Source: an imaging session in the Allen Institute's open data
# A motor cortex neuron whose bursts stop short in trials, and neighbours that register 0.7 mm

For 26 minutes, one neuron in a mouse's motor cortex controlled a water spout. Whenever the cell was active during a trial, the spout stepped toward the mouth. The mouse earned water on three trials in four, which looks like skilled control. Yet the neuron never improved, and its activity before the task began would have done about as well. Its bursts stopped short in trials but ran on between them, where they only postponed the next chance to drink.

Several of its neighbours followed the spout and the act of drinking with great precision. Different cells marked the start of licking, its continuation and its end. On a third of drinks the spout happened to stop one step closer than usual, a difference of less than a millimetre. That was enough to change which cells dominated, and two neurons revealed the spout's position on 66 of 67 drinks.

## The circuit and the task

The cells lay 125 µm below the surface of primary motor cortex, in upper layer 2/3. Excitatory neurons in this layer combine sensory and thalamic input, excite one another, and drive the deeper layers that project to the brainstem and spinal cord. In this eight-month-old male mouse they expressed the slow calcium indicator GCaMP6s. Activity is given as ΔF/F, the fractional rise in fluorescence, so 1.0 means a doubling. A "burst" here is a stretch of high fluorescence that probably contains many spikes.

The experimenter picked 21 regions to monitor. One duplicated the controlling cell, which leaves that "conditioned neuron" and 19 neighbours. They were imaged about 19 times a second, for four minutes of rest and then, after one aborted trial, for 90 trials. The head-fixed mouse sat in a tube, so there was no running to measure. Its earlier training is not recorded.

Each trial began with the spout withdrawing, followed 0.18 s later by a tone. While the conditioned neuron exceeded a fixed threshold, about 0.9 ΔF/F, the spout advanced in 0.685 mm steps, faster when the cell was brighter. Nine steps within 10 s made water available for a lick. The spout then stayed where it was. After a programmed pause of several seconds, the next trial could begin only once the neuron had stayed below threshold for half a second. Every pause included a command for 1 to 6 s of blue light, but whether any light was delivered, or where, is not recorded.

In a published study of this task, mice raised the conditioned neuron's activity 2.2-fold on average within 40 trials, and their hit rates rose with it (Daie et al., 2026, bioRxiv preprint). This session took another course.

## The conditioned neuron

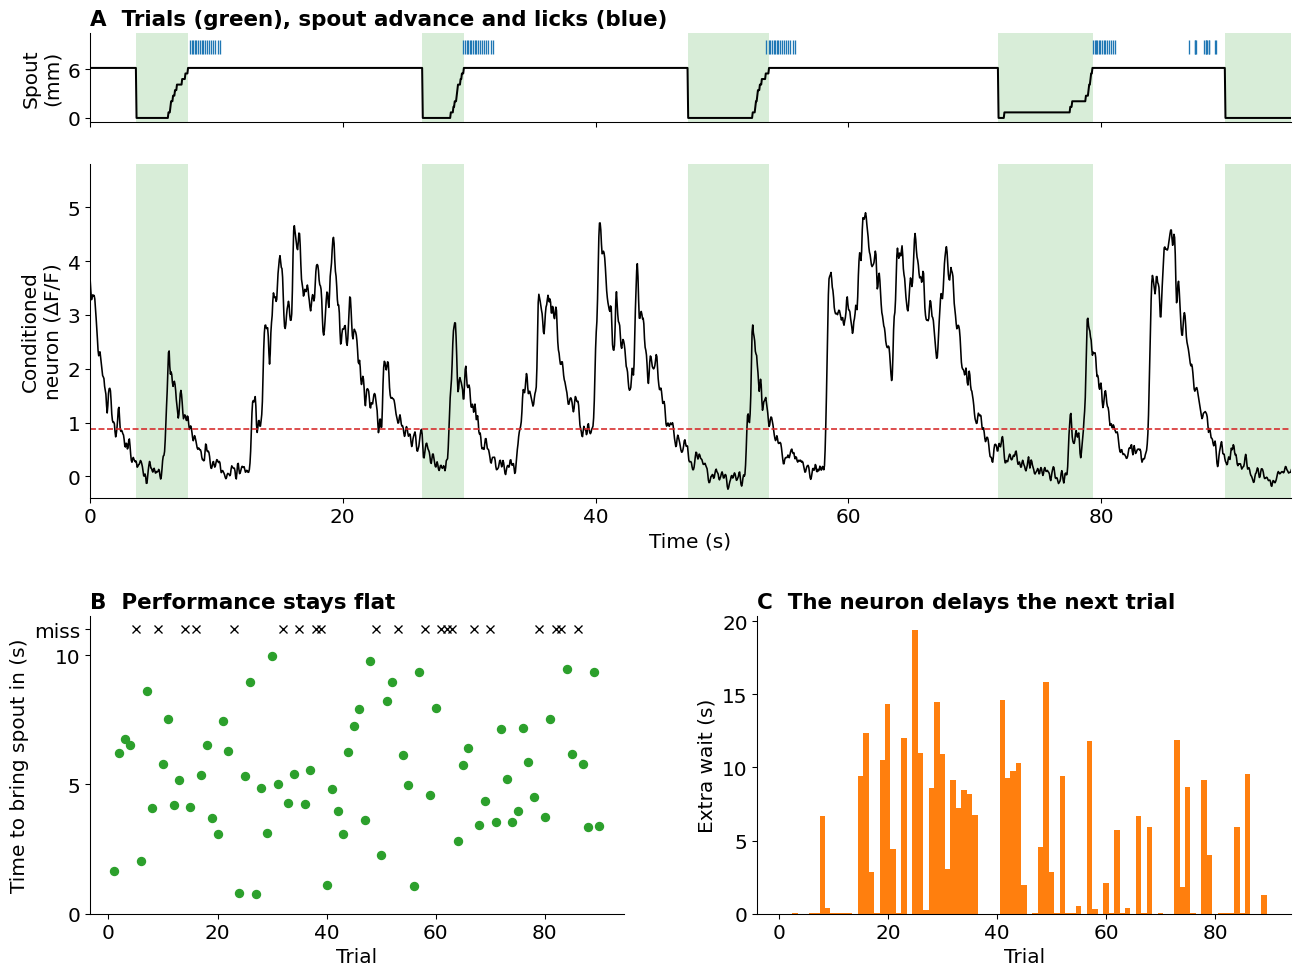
### 1. Resting activity was enough to earn the rewards

The mouse succeeded on 69 of 90 trials: 25, 23 and 21 in successive thirds of the session. Successful trials took a median of 5.3, 5.0 and 5.2 s in those thirds (panel B). The neuron's activity in the second before water did not grow either, averaging 1.7 ΔF/F over the first third of rewards and 1.5 over the last.

The experimenter chose the cell during the rest period and set the threshold (dashed line, panel A) near its median brightness, so at rest it already spent 57% of its time above threshold. It began 15.0 bursts per minute of quiet time at rest, 13.1 between trials and 12.6 during trials. The rate in trials was 0.84 times the resting rate (95% interval 0.54 to 1.36), so an open trial did little or nothing to make a burst more likely.

A simple model of the spout reproduced the outcome of 87 of the 90 real trials. Fed the resting activity instead, it won 13 of 16 imaginary trials, or 81%, against the real 77%. With the resting signal dimmed to allow for later fading, it won 72%. Four minutes of rest is a small sample, but the hit rate gives no evidence of deliberate control.

One possible reason is that the task asked too little. Strengthening the inputs to one cell requires some outcome that favours stronger input, and here waiting about five seconds usually worked. Mice in the published study, however, did improve with thresholds set at the resting median.

### 2. Most of its output came when it could only cost time

The intervals between drinking, or a failed trial, and the next trial took up 45% of the session. They held 81% of the neuron's above-threshold signal. Trials took up 38% of the time and held 13%. Panel A above shows a marked example, with brief peaks inside trials and large plateaus between them.

The rules create much of this contrast, because activity ends a trial but lengthens an interval. Replayed through the same rules, the resting activity put a similar 16% of its signal in trials. The real neuron differed mainly in the 3.5 s after water, which held 5% of its signal against 33% in the replay.

The neuron delayed 41 of 89 trial starts by more than a second, with a median delay of 8.7 s (panel C). Delays added up to 345 s, or 22% of the session. They occurred after 1 of the first 14 trials, 23 of the next 31 and 17 of the last 44. Over those stretches, chosen by eye, the mouse earned 3.6, 2.4 and 2.7 rewards a minute.

Daie and colleagues also saw intervals lengthen, by about 1.2 s on average, alongside gains within trials. Here the cost came without the gain, and it need not have been learned. The replayed resting activity delayed about half of its trial starts and also lost 22% of the time, or 12% when dimmed. The cell's habit of making long bursts is probably enough.

The blue-light command, and with it the pause, also grew after a long trial or delay, giving one delay more room to produce another. Bursts began no more often during the command, at 12 per quiet minute, but with no pauses free of it, an effect of light cannot be excluded.

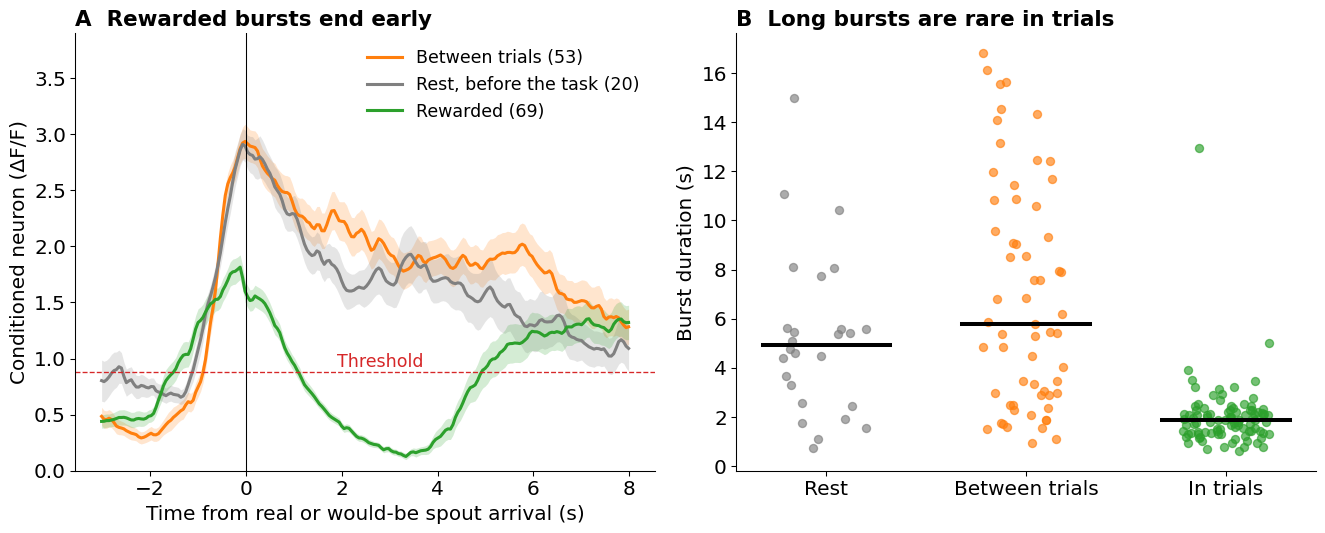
### 3. Bursts in trials ended early

Trials changed how the neuron stopped. Its bursts lasted a median of 4.9 s at rest and 5.8 s between trials, but only 1.9 s when they began in a trial (panel B). Between trials, 35 of 61 bursts exceeded five seconds. In trials, 2 of 95 did.

Many unrewarded bursts were large enough to have brought the spout in, and they show what the cell does when nothing arrives (panel A). Two to three seconds after the would-be arrival, it was still above threshold in 44 of 53 bursts between trials and 17 of 20 at rest. After a real arrival, it was above threshold in none of 69. Rewarded bursts were smaller on average, but size does not explain this. Among bursts matched at about 2.5 ΔF/F, rewarded ones fell to 0.4 and those between trials only to 1.8.

The fall had a time constant of 1.2 s, roughly what this indicator would show if spiking simply stopped. No new burst began sooner than 3.3 s after water.

Water is unlikely to be the first trigger. Bursts inside and outside trials rose alike for about 0.3 s and had separated by 0.6 s. The spout took its first step a median of 0.2 s into a burst, whereas water came at 1.2 s. A plausible account is that the mouse senses the approaching spout and drops what it was doing in order to lick. In the published task, a pole on the spout lets the whiskers follow its approach. If this account is right, the neuron's own effect on the world feeds back to silence it, and the short peak before each reward is an interrupted version of its ordinary activity. The alternative is that waiting in a trial is a state that permits only short bursts. Moving the spout at random times would separate the two.

### 4. It belonged to a small group that gave way to drinking

The conditioned neuron was unrelated to most of its neighbours, with a median correlation of −0.03. Two were clear partners, at 0.55 and 0.34. Seven of the 20 cells, including these three, dimmed during drinking. The closest partner fell from 2.9 to 0.3 ΔF/F around a real reward, but stayed high, between 3.9 and 5.0, around a would-be one.

Activity in the neuron and its two partners came with shifts of the brain in depth of about 1 µm. The correlation with depth had a magnitude of 0.51 for the conditioned neuron and 0.73 for its closest partner. Such shifts often accompany body movement, so these cells may take part in fidgeting or postural adjustments that stop when the mouse drinks. No video was available to check.

The shifts are unlikely to have created the signal. The bursts were several times the baseline brightness and decayed like calcium. When the brain became steadier in the second half of rest, the neuron still spent 55% of its time above threshold, against 60% before. With the brain near its usual depth, it was still above threshold twice as often between trials as in them (44% against 22%). Whether the group falls silent through local inhibition or by losing its input remains open.

## The neighbours

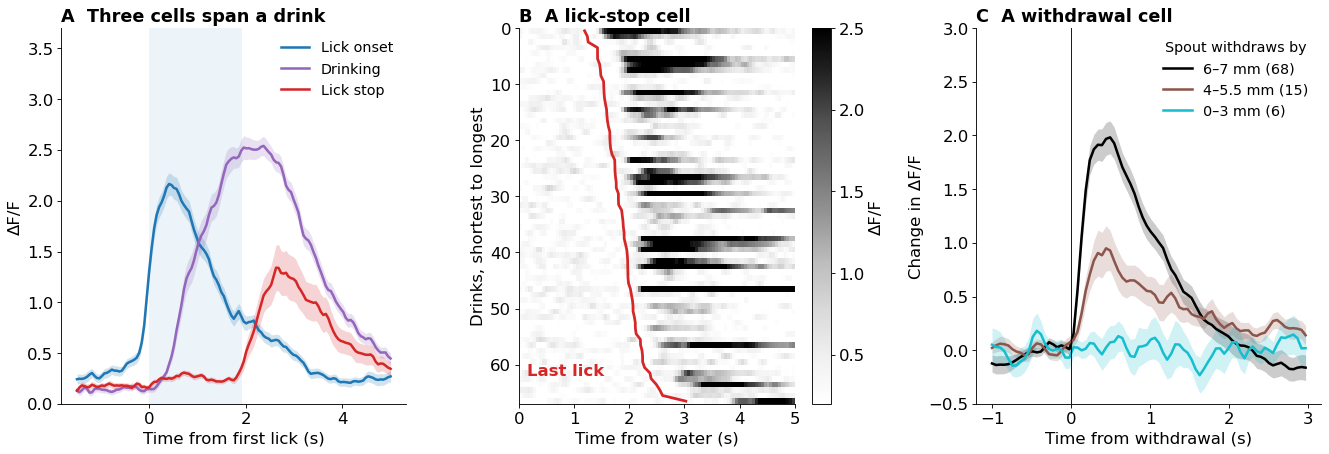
### 5. Separate cells marked the start, course and end of a drink

Eighteen of the 20 cells changed their activity at trial start or around licking, beyond what randomly shifted event times produced. Because the cells were hand-picked, this fraction does not describe the whole layer.

A drink was a run of licks at about 7 per second, lasting 1.2 to 3.0 s after the water came. Two cells marked its onset, reaching half their peak at the first tongue contact and 0.2 s later. Two "drinking cells" built up more slowly, reached half their peak at about one second, and peaked within 0.2 s after the last lick. All four were nearly silent at rest, spending under 1% of the time above 1.0 ΔF/F. Panel A shows one cell of each kind, with a typical drink shaded.

Three other cells fired when licking stopped, each on 36 to 46% of drinks. Their steepest rise came 0.4 to 0.6 s after the last contact. They were not timing a fixed delay from the water: for each extra second of licking, their responses came 0.8 to 1.1 s later (panel B). One of them also responded when the spout withdrew, and another, more weakly, at the first lick. Neither brain motion nor a shared background glow readily explains cells that light up one after another while others dim.

Seventeen bouts of licking brought no water. Both onset cells responded to them, and one stop cell responded at least as strongly as after a real drink (1.2 against 0.8 ΔF/F). These cells therefore follow licking rather than water. Another stop cell (0.04 against 1.2) and one drinking cell (0.1 against 2.6) barely responded. They might need water or swallowing, but dry bouts were much shorter and mostly aimed at a more distant spout, so that is unproven.

Cerebellar Purkinje cells are known to change their firing before lick bouts start and stop (Gaffield et al., 2022, eLife). The stop cells here probably came too late to issue a stop command. They more likely report the transition, or accompany what follows it, such as closing the mouth.

### 6. The trial-start response depended on the spout, not the tone

Three cells responded sharply when a trial began. The fastest reached half its peak about 0.13 s after the spout began to withdraw, around the time of the tone.

Failed trials left the spout stranded at different distances, so the next withdrawal varied while the tone stayed the same. This cell's response averaged 1.73 ΔF/F after a full withdrawal, 0.75 after 4 to 5.5 mm and 0.04 after less than 3 mm (panel C). Memory of the last reward cannot be the whole explanation. Among the 21 failures alone, all three cells responded more to longer withdrawals, with rank correlations of 0.72 to 0.79.

The fastest cell hardly responded to the spout's stepwise approach (0.12 ΔF/F). It may sense a nearby object sweeping away past the whiskers or face, plausibly through input from somatosensory cortex. Motor noise or a quick facial reaction could also drive it. In each case, what looks like a response to the go cue is mostly a response to the moving apparatus.

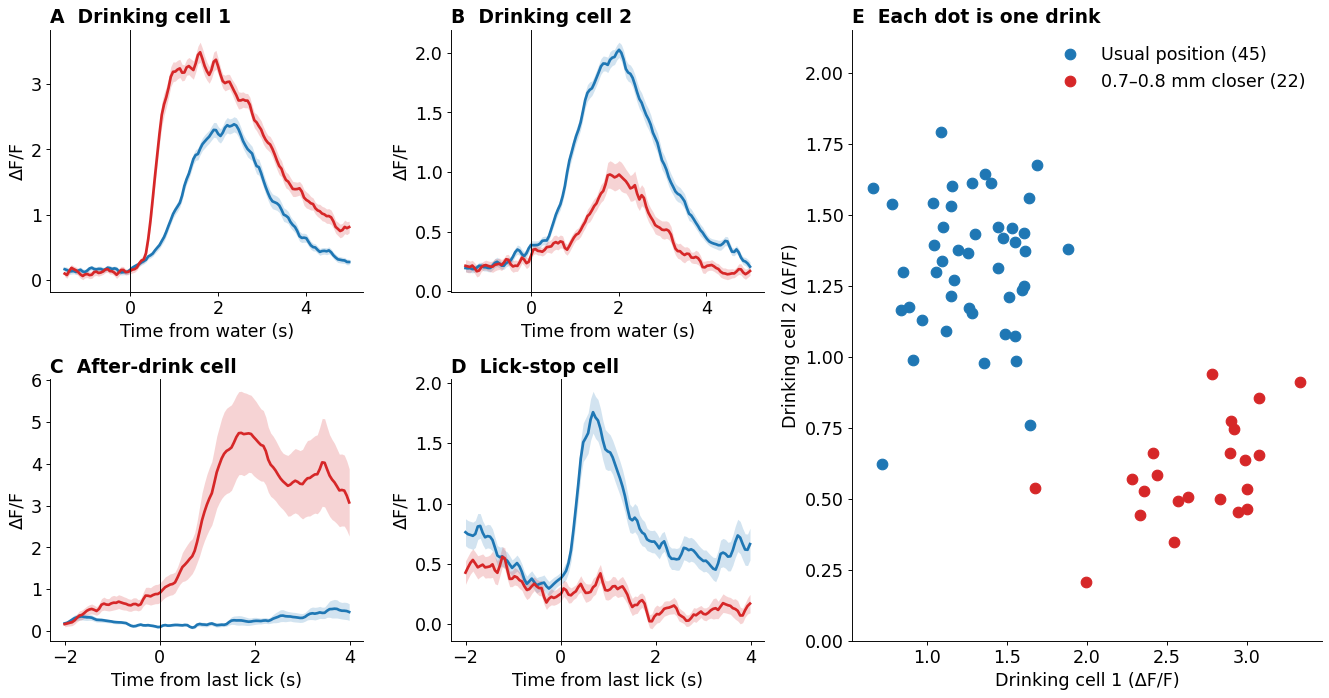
### 7. One extra step changed which cells were active during and after drinking

The spout could keep advancing in the tenth of a second or so between its arrival and the rewarded lick. Of 67 fully recorded drinks, 45 followed the usual nine steps (blue). The other 22 followed at least one more (red), which by the motor's settings left the spout 0.7 to 0.8 mm closer. The two kinds were mixed throughout the session.

Eight of the 19 neighbours distinguished them during drinking, five preferring the closer spout and three the usual one. The two drinking cells changed in opposite directions (panels A and B). One rose earlier with the closer spout and doubled its mean activity, from 1.3 to 2.7 ΔF/F. The other halved, from 1.3 to 0.6. Over the whole session these two look like partners, with a correlation of 0.67. From drink to drink they trade off, at −0.66, but only because the two positions form separate clusters (panel E). At a fixed position the trade-off disappears.

The difference outlasted licking. One cell averaged 3.7 ΔF/F after close drinks and 0.2 after usual ones (panel C). Its response emerged only about seven minutes into the task, having averaged 0.5 after the first six close drinks. One of the stop cells had the reverse preference, at 0.2 against 1.0 (panel D). This need not be a memory, since the spout stayed in place.

Two cells, chosen and calibrated on other drinks, identified the position in 66 of 67 cases. Randomly chosen neighbours averaged 75% correct with two cells, 92% with five and 97% with ten, where chance is 50%. This tiny displacement was about as easy to read as whether the mouse was drinking at all, which five neighbours got right 87% of the time from equally long stretches of activity.

The extra step was not random, because it followed stronger bursts of the conditioned neuron. Close drinks also had faster licking (7.6 against 7.1 per second), were shorter, and differed in brain depth by 0.7 µm. However, allowing for all of these and for time in the session left at least 85% of the effect in both drinking cells. The neighbours' activity in the second before arrival did not predict the position (58%, within the range of chance), which argues against an earlier difference in arousal.

Neurons in the tongue and jaw region of motor cortex are known to encode lick direction (Mayrhofer et al., 2019, Neuron). The cells here may be similarly tuned to how far the tongue must reach, or to where the apparatus touches the mouth or whiskers. The data cannot separate movement from touch. They do show that much of what would pass for random variability in a "reward response" had a small physical correlate.

## What this session suggests

In this one mouse, two sets of cells in a small patch of upper motor cortex took turns, while a few others marked the spout's withdrawal. One set was active at rest and between trials, possibly along with body movements. The other was nearly silent until the mouse licked, and then followed the timing and geometry of the drink. The reward was wired to a member of the first set, so each success led to the behaviour during which that cell was silent.

It is tempting to think that this hindered learning, since the cell had often already begun to fade when the water came. One session cannot show that, and the easy threshold may be explanation enough. The firmer conclusion is that a high hit rate and a crisp peak before reward can both arise with no measurable increase in the neuron's drive during trials.

